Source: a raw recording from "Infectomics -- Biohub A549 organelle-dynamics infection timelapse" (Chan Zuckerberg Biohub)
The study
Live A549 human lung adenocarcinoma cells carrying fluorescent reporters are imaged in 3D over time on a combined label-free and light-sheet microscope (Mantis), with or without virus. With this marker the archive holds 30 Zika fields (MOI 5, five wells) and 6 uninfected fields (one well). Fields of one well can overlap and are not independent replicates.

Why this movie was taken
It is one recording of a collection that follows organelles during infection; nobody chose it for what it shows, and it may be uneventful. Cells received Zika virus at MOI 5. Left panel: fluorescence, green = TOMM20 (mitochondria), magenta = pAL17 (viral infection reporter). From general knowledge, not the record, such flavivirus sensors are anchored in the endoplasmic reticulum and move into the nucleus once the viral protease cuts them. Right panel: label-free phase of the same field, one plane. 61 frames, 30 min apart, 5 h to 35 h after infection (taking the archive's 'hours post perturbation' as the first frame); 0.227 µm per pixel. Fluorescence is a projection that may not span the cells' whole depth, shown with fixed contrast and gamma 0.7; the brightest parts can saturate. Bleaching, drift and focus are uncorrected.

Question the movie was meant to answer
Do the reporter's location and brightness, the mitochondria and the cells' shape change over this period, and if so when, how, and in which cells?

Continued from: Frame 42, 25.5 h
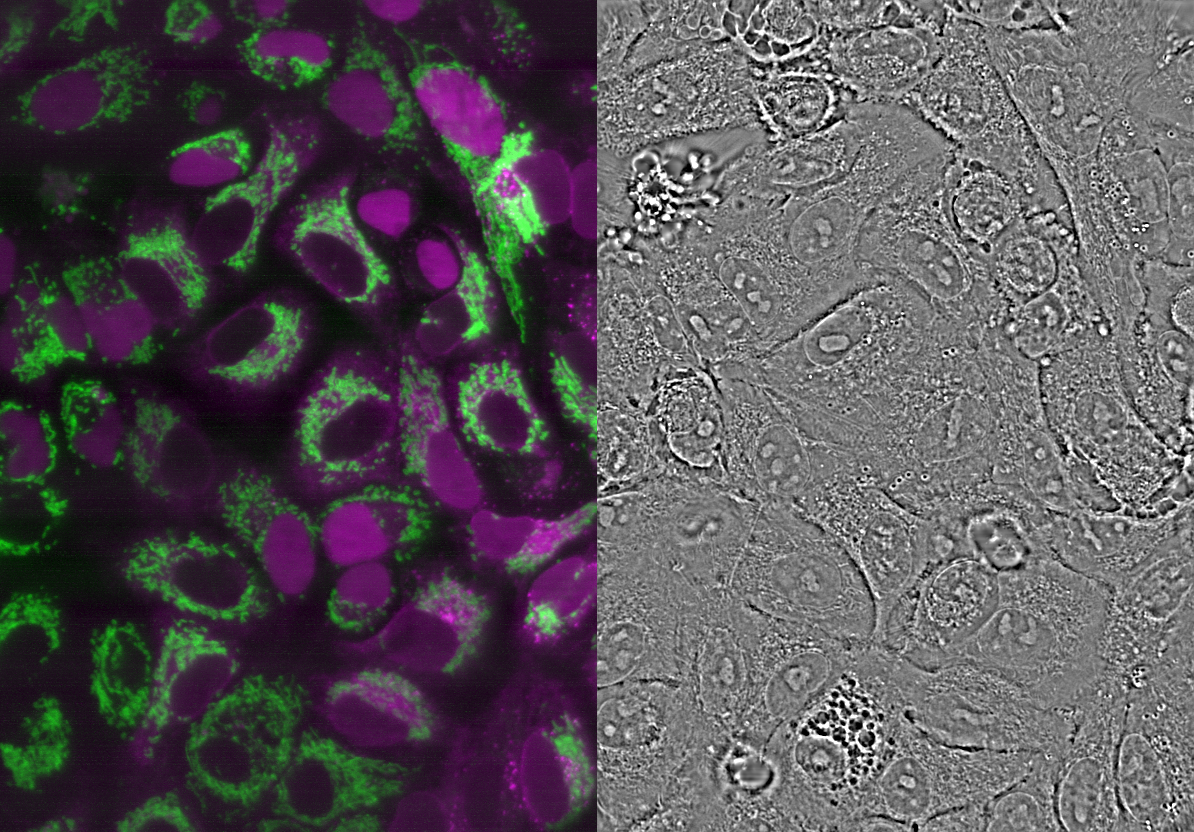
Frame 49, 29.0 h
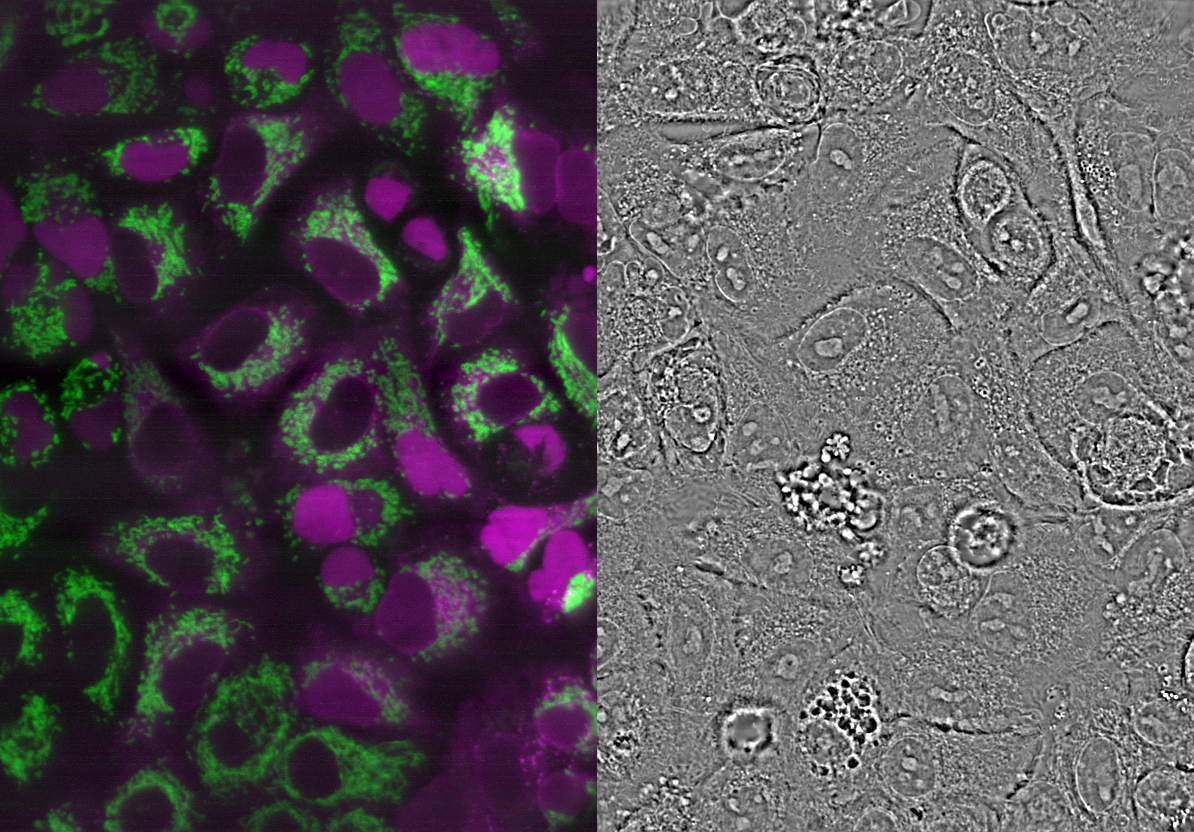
Reporter-positive cells are diverging further: some gain nuclear pAL17, while others deteriorate or die. In the lower centre, a moderately positive cell keeps filamentous mitochondria through 27.0 h, contracts with a shrunken nucleus by 28.0 h, then blebs and loses its fluorescence by 28.5 h. This abrupt collapse suggests final membrane rupture, with no long phase of visible mitochondrial breakdown. Another body blebs at the right edge.

Nearby, two pAL17-rich cells brighten strongly, consistent with continued cleavage and import, though contraction may contribute. The granular right-edge body, whose nuclear signal had faded, regains it in the same place, and by 27.0 h shows a bright, notched nucleus, perhaps indented by vacuoles. It is probably the same cell, still intact; a second nucleus sliding into view is possible. The two reporter-positive daughters survive, but their nuclei shrink by about a quarter and turn angular, so their recovery did not last. The long mitochondrial tail beside the elongated positive withdraws; its networks remain.

Proliferation continues: a lower-right cell with moderate nuclear reporter is in metaphase at 27.0 h and is two daughters by 27.5 h, both with re-formed nuclei by 28.0 h. Most pAL17-poor cells keep dark nuclei and filamentous mitochondria.

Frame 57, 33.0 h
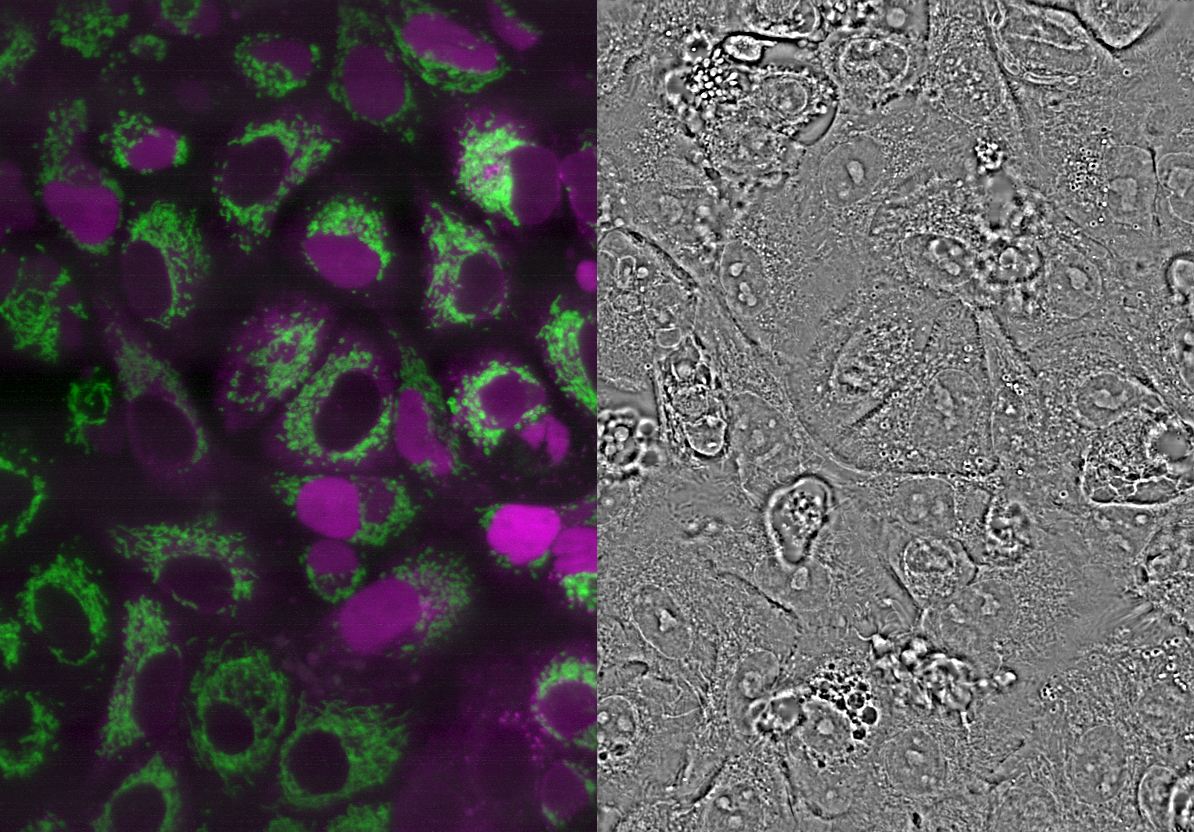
Both daughters of the divided reporter-positive cell have now died. One loses its bright nuclear pAL17 by 31.0 h and the other by 33.0 h, leaving blebbed debris in phase. They passed through mitosis with released reporter and lived 10 to 12 hours afterward, so death lags cleavage by many hours. The abrupt losses suggest final membrane rupture, with infection the likely but unproven cause. A lower-centre cell with moderate nuclear reporter likewise contracts and blebs by 30.5 h and fragments by 31.0 h, while blebbing bodies appear at the left edge.

Reporter release is also reaching cells that were recently weak. The cell beside the daughters gains nuclear pAL17 steadily, about doubling over the interval while its nucleus shrinks by about a fifth; compaction may contribute, but protease cleavage and import fit. Its mitochondria gather into a cap beside the nucleus and stay filamentous. A larger lower-centre nucleus brightens by over two-thirds without shrinking, which is stronger evidence. Beside the notched nucleus, a cell with only weak nuclear reporter already has short, partly ring-shaped mitochondria by 31.5 h, possibly stress.

One pAL17-poor cell now has mitochondria across its formerly clear nuclear zone, perhaps entering mitosis, though it has not rounded. Several neighbours keep dark nuclei and intact networks.

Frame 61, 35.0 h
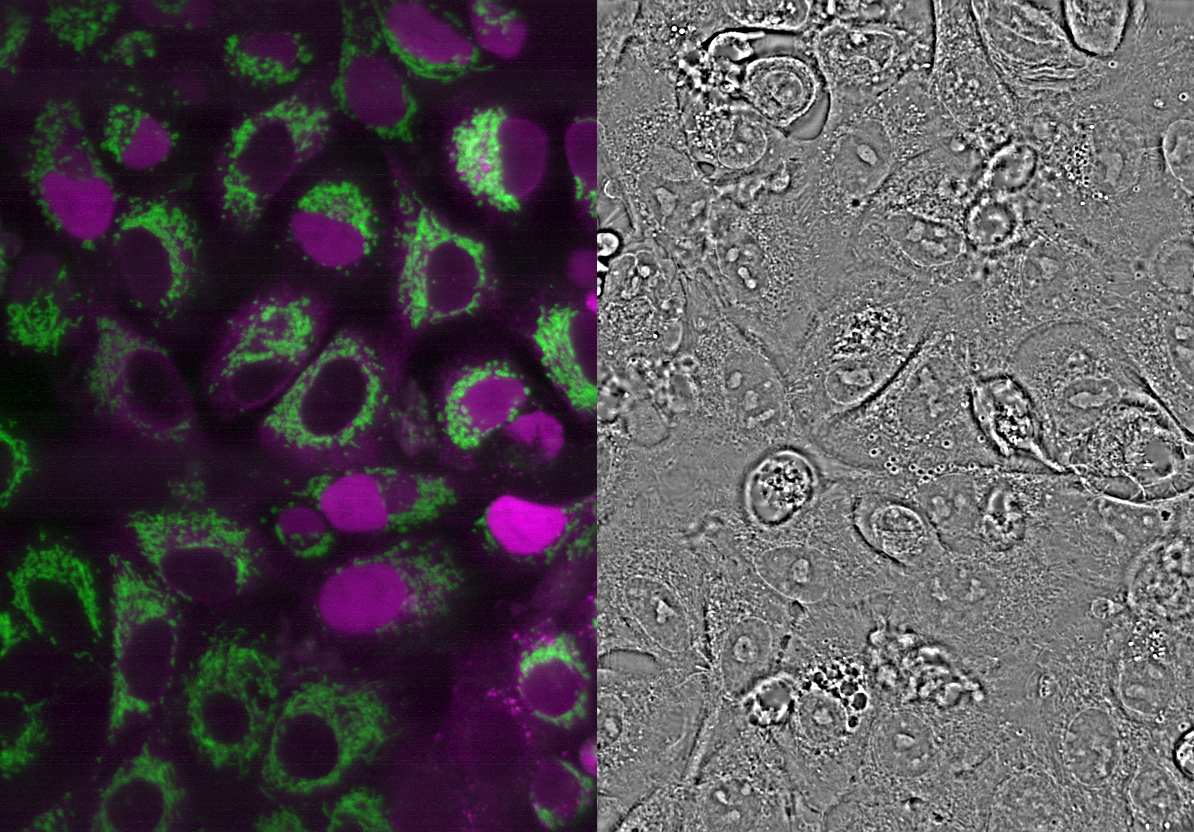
Three deaths cluster near 33.5 h, so damage is still spreading as the recording ends. Between the central pair and its right-hand neighbour, a flat cell with moderate nuclear pAL17 and mostly elongated mitochondria loses its fluorescence and blebs within half an hour, then shrinks to a remnant. A compact, vacuolated cell at the left blebs and fragments, and the cell beside the brightest positive loses its nuclear pAL17, leaving a granular body. Abrupt reporter loss again suggests membrane rupture.

The right-hand neighbour gains about half again in nuclear pAL17 by 35.0 h, without its nucleus shrinking much. Its mitochondria are short and beaded, but they were so before most of this gain, so the order does not suit reporter release causing fragmentation. Infection not yet reported, stress or ordinary variation could explain it; Zika did increase fragmentation in retinal epithelial cells [PMC7381349]. Other strong positives survive with extended or capped networks, so fragmentation is not a consistent consequence.

The pAL17-poor cell I thought might enter mitosis instead shows an intact, dark nucleus beside clustered mitochondria, which probably overlay it earlier. Several neighbours still have dark nuclei, so infection remains uneven or partly unreported.

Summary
Zika polyprotein is made and cut at the ER. If pAL17 works like related sensors, viral protease frees its ER-anchored fluorescent part to enter the nucleus. At 5 to 8 h the A549 sheet mainly moves and divides, with filamentous mitochondria and reporter in cytoplasmic haze and puncta. The upper pAL17-rich, TOMM20-poor cell begins to shift by about 10 h; from 11 to 12 h it and a similar right-edge cell gain bright nuclei as their cytoplasm dims, a change that lasts for hours. The elongated upper-right cell follows from 12 to 15 h and the lower-left cell by 16 h; other nuclei brighten gradually until 35 h, against a background that fades by about half. Division continues alongside, including in one strong positive (19.5 to 21 h). Damage appears at 17.5 h. From 21 h, scattered cells contract, bleb and abruptly lose fluorescence, probably through membrane rupture, with three deaths near 33.5 h. The right-edge positive instead fades slowly from 22 to 24.5 h, and a notched nucleus brightens in the same body by 27 h. Mitochondria shift, cap the nucleus or stretch, but mostly stay filamentous. Infection probably drives much of this, yet many cells still have dark nuclei and intact networks at 35 h.

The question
Largely answered for the reporter. The upper and right-edge TOMM20-poor cells have dim or matching nuclei at 8 h but bright ones at 12 to 15 h, and later positives stand out at 35 h. In sampled frames of two uninfected fields from one well, no nucleus became sharply bright, even in pAL17-rich, TOMM20-poor cells, whereas another infected field showed the same change. Shape changes are clear but less specific, since mitosis, motility and death all round cells; collapse and remnants at 21 to 22, 24.5, 28.5 and 31 to 35 h show death, and comparable debris did not accumulate in those uninfected fields. Mitochondria show no consistent response: networks persist beside bright nuclei at 15, 22 and 35 h, and in one cell beading came before most of the nuclear gain. Infection is therefore well supported as the cause of reporter release, but without viral staining it is unproven for any single cell or death.

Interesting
First, a reporter-positive cell divided (19.5 to 21 h) and both daughters regained bright nuclei, then died by 31 and 33 h. Cleaved reporter, and perhaps infection, can pass through mitosis. I am confident of the division, less so of inherited infection; lineage tracking followed by viral RNA or NS3 staining would test it.

Second, the earliest strong positives had abundant pAL17 and little visible TOMM20. High sensor expression may simply make cleavage easier to detect, leaving pAL17-poor infected cells silent; it does not by itself fill the nucleus, since similar uninfected cells kept dimmer nuclei. This is tentative, from two cells; compare response time with starting expression across fields, then stain for viral protein.

Third, a heavily vacuolated cell at the bottom keeps its vacuoles and a nucleus from 5 to 35 h, whereas other vacuolated cells die. It makes little pAL17, so its dim nucleus does not show whether it is infected, and an uninfected cell also carries refractile vesicles throughout. Vacuolation alone may therefore not predict infection or death. I am fairly sure it persists, unsure what the vacuoles are; ER, lysosome and lipid markers in infected and uninfected cells could identify them.

